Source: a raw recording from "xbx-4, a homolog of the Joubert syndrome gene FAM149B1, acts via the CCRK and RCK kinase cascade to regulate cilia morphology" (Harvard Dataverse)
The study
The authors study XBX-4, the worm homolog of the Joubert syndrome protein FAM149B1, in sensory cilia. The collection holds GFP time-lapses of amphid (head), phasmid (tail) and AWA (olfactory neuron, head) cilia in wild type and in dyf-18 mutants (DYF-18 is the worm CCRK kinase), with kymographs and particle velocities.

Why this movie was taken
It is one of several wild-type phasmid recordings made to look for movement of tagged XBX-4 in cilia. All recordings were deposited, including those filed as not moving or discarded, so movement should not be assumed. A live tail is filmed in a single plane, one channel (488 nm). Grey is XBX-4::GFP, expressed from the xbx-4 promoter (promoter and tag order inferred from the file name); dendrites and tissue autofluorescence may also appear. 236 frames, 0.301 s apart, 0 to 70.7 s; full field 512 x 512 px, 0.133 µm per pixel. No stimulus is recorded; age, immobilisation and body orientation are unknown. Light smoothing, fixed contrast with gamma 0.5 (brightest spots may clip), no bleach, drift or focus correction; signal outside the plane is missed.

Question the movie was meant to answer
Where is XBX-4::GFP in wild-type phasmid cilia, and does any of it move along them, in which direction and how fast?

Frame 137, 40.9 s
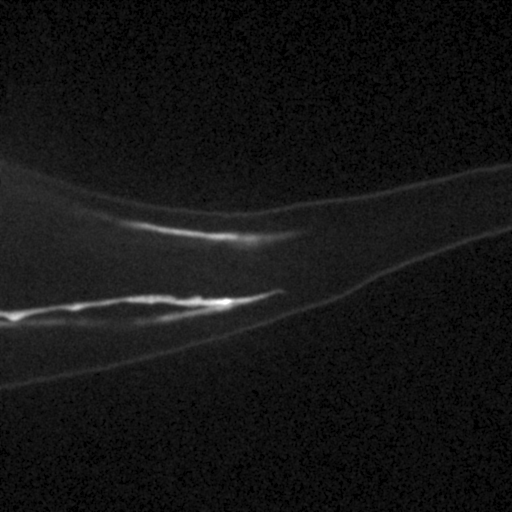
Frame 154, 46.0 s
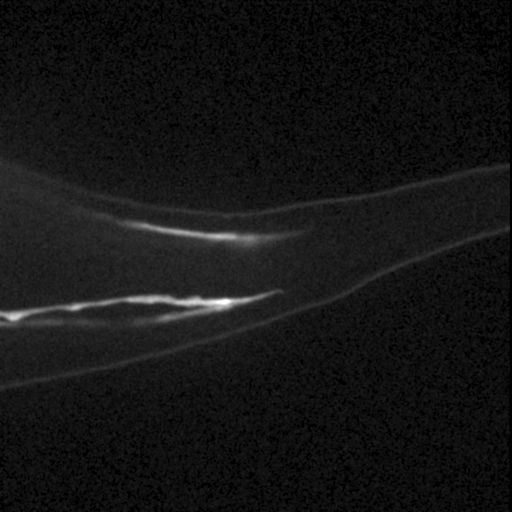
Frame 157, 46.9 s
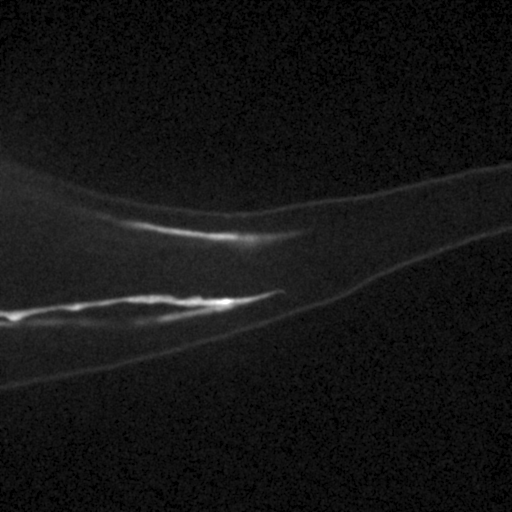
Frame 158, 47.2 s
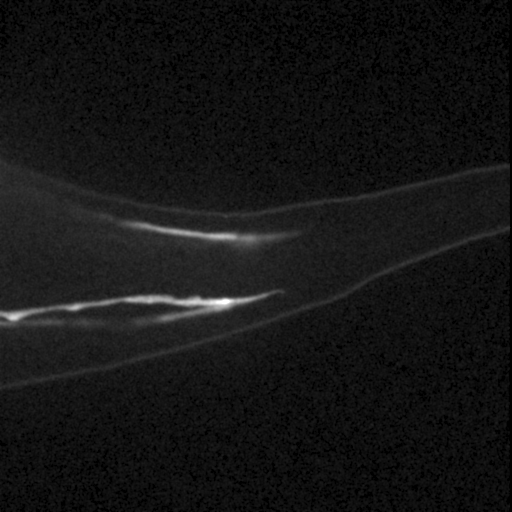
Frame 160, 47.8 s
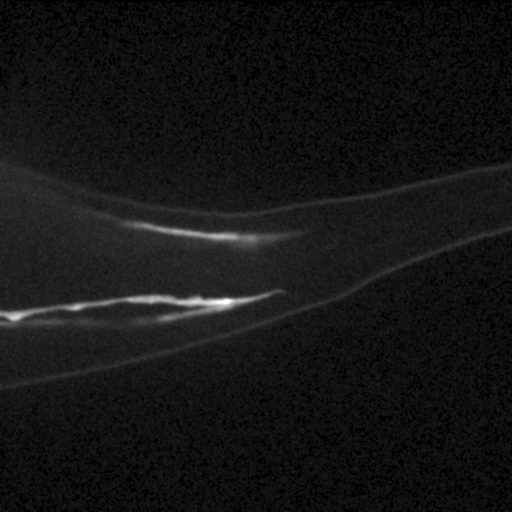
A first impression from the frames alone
One XBX-4 pulse leaves the base slowly and nearly doubles its speed in mid-cilium. Measured in the notes: a pulse creeps from 0.7 to 2.4 µm beyond the bright base at about 0.4 µm/s from 36 s, with a darker gap behind it, then runs from 2.4 to about 5 µm at about 0.75 µm/s by 44.5 s. A diffusing packet would spread and slow, so this suggests motor-driven carriage. Established knowledge: in worm cilia slow kinesin-II passes trains to faster OSM-3. Inference: XBX-4 stays with the train through this handover, so it could be IFT cargo or a train-associated regulator. The alternative is two successive pulses in the two neighbouring cilia joined into one track.

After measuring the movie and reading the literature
Ciliary protein pulse appears to speed up outward
In one worm tail, two outward pulses of the cilium protein XBX-4 look slow near the base and faster further out, as known cilium transport does, but overlapping pulses in two neighbouring cilia could explain part of this and other recordings barely repeat it.

Sensory cilia in the worm tail are built and maintained by trains of protein that kinesin motors carry outward. The first reader saw one packet of XBX-4::GFP leave the base slowly and then nearly double its speed.

The evidence against comes first. The improvement from allowing a speed change is within the range of shuffled kymographs. The signal forks beyond 2.4 µm, so at least two trains are probably involved, and no IFT marker was imaged. No test of motor identity can be run here.

Outward movement is nevertheless seen. With frame-wide flicker removed, the track scores 1.32, against 1.02 for the highest of 60 whole-movie shuffles and 0.66-0.68 in the dendrite. Without that correction the dendrite scores as high as the cilium (1.20 and 1.51 against 1.36), and the best inward score in the cilium (1.07) also passes the shuffle, so the shuffle is lenient. Peaks pass 1.6 µm at 38.2 s, 2.4 µm at 40.3 s and 4.8 µm at 43.0 s. Speeds are 0.40 µm/s up to 2.5 µm and 0.80 beyond, so the reader's numbers reproduce. A second track, at 50 s, has the same order: 2 of 2 tracks above the null in this movie are faster distally.

Constant-speed pulses injected into the movie's own noise look this kinked in 0-4% of cases. The organ holds two cilia side by side (established knowledge), and averaging over 5 pixels mixes them. Simulated crossing trains of constant speed mimic the kink in 4-12% of trials. The lower side alone keeps a weak acceleration; the upper side alone shows almost none. I favour real acceleration plus overlap, at 0.55.

Repetition is weak. Support for distal speed-up is 0.95 pooled over this movie and 0.86 without this pulse; wt_204 gives 0.86 and wt_222 0.45. wt_204 has one track above the null, whose order depends on flicker removal; wt_222 and wt_215 have none after removal. In the one mutant movie tested, no clear pulse is present although injected ones are found in 15 of 15; one movie cannot show a genotype effect.

The likely biology is ordinary for a passenger of intraflagellar transport. In phasmid cilia, known IFT components are slow in the transition zone and faster beyond it (PMC11043347); dynein light chains run at about 0.77 then 1.2 µm/s (PMC3112216). What would be new is only that XBX-4 follows this profile. Transition-zone slowing and motor handover cannot be separated here, because the base is a bright, partly clipped blob. The deposit already includes XBX-4 kymographs and velocities; the paper could not be opened.

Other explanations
1) Two trains in the two adjacent cilia, one near 0.4 and one near 0.65-0.8 µm/s, meeting near 2.4 µm and read as one kink. FOR: fork, lateral shift, mid-track dip, almost no kink in the upper side alone; the 5-px lateral averaging mixes both cilia. AGAINST: simulated crossing trains gave this gain and ratio in only 4-12% of trials; a second track at 50 s has the same slow-fast order. About 0.28 that it accounts for the whole speed change.
2) One constant-speed pulse near 0.7 µm/s plus noise. FOR: gain within shuffled range. AGAINST: 0-4% of injections look as kinked. About 0.12.
3) Drift, flicker or focus artefact. FOR: uncorrected dendrite scores are as high as the cilium's. AGAINST: they vanish with flicker removal (0.66-0.68) while the cilium track stays at 1.32; shifts are at most 0.2 px. About 0.03.
4) Diffusing packet. AGAINST: peak position advances without slowing. About 0.02.
Within the best explanation, slow transition-zone passage cannot be separated from kinesin-II to OSM-3 handover: the base is a bright, partly clipped blob about 1.5 µm wide, so distance from the true base is uncertain.

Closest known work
Nearest opened: PMC11043347 (passages read), single-molecule tracking in phasmid cilia. Kinesin-II velocity rises from about 0.1 to 0.35 µm/s across the transition zone, then increases substantially after about 1 µm; dynein is slow near the base and speeds up; a handover zone lies just beyond the transition zone. Same: cell type and position-dependent acceleration. Differs: known IFT parts, not XBX-4; single molecules. Left as new, if it holds: the same speed profile for XBX-4.
PMC3112216 (passages read): dynein light chains 0.75-0.79 (middle) and 1.19-1.25 µm/s (distal). Same: two-speed cargo. Differs: protein, and a slow phase twice as fast as here.
PMC7018031 (passages read): in-vitro kinesin-II crowding; restates gradual handover.
PMC9391949 (passages read): XBX-4 regulates DYF-18; no XBX-4 motility in those passages.
PMC13126320 (passages read): xbx-4 behaviour; no XBX-4 transport in those passages.
PMC10281263 (searched for xbx-4): only a citation.
PMC8692433: source paper, could not be opened.

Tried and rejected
Lag correlation without flicker removal was dominated by zero lag in wt_215, wt_222 and the distal cilium, so it was redone. After removal, pooled inward scores equal or exceed outward ones beyond about 3.2-4 µm in the main movie, and in wt_215 in every cilium bin, so those pooled speeds are not used. The pooled early part of the main movie (before 34 s) shows no outward preference beyond 2.4 µm. Two-segment fits of other 4-s windows varied, several at grid limits and one (8 s) in the opposite order, 1.5 then 0.2 µm/s. The first shuffle searched only a 5-s window, so a whole-movie null was run. The first report said the dendrite showed no comparable diagonal; that holds only after flicker removal. dyf-18_176 first lacked a positive control; one was added. The upper organ of the main movie, dyf-18_183 and unopened recordings were not analysed.

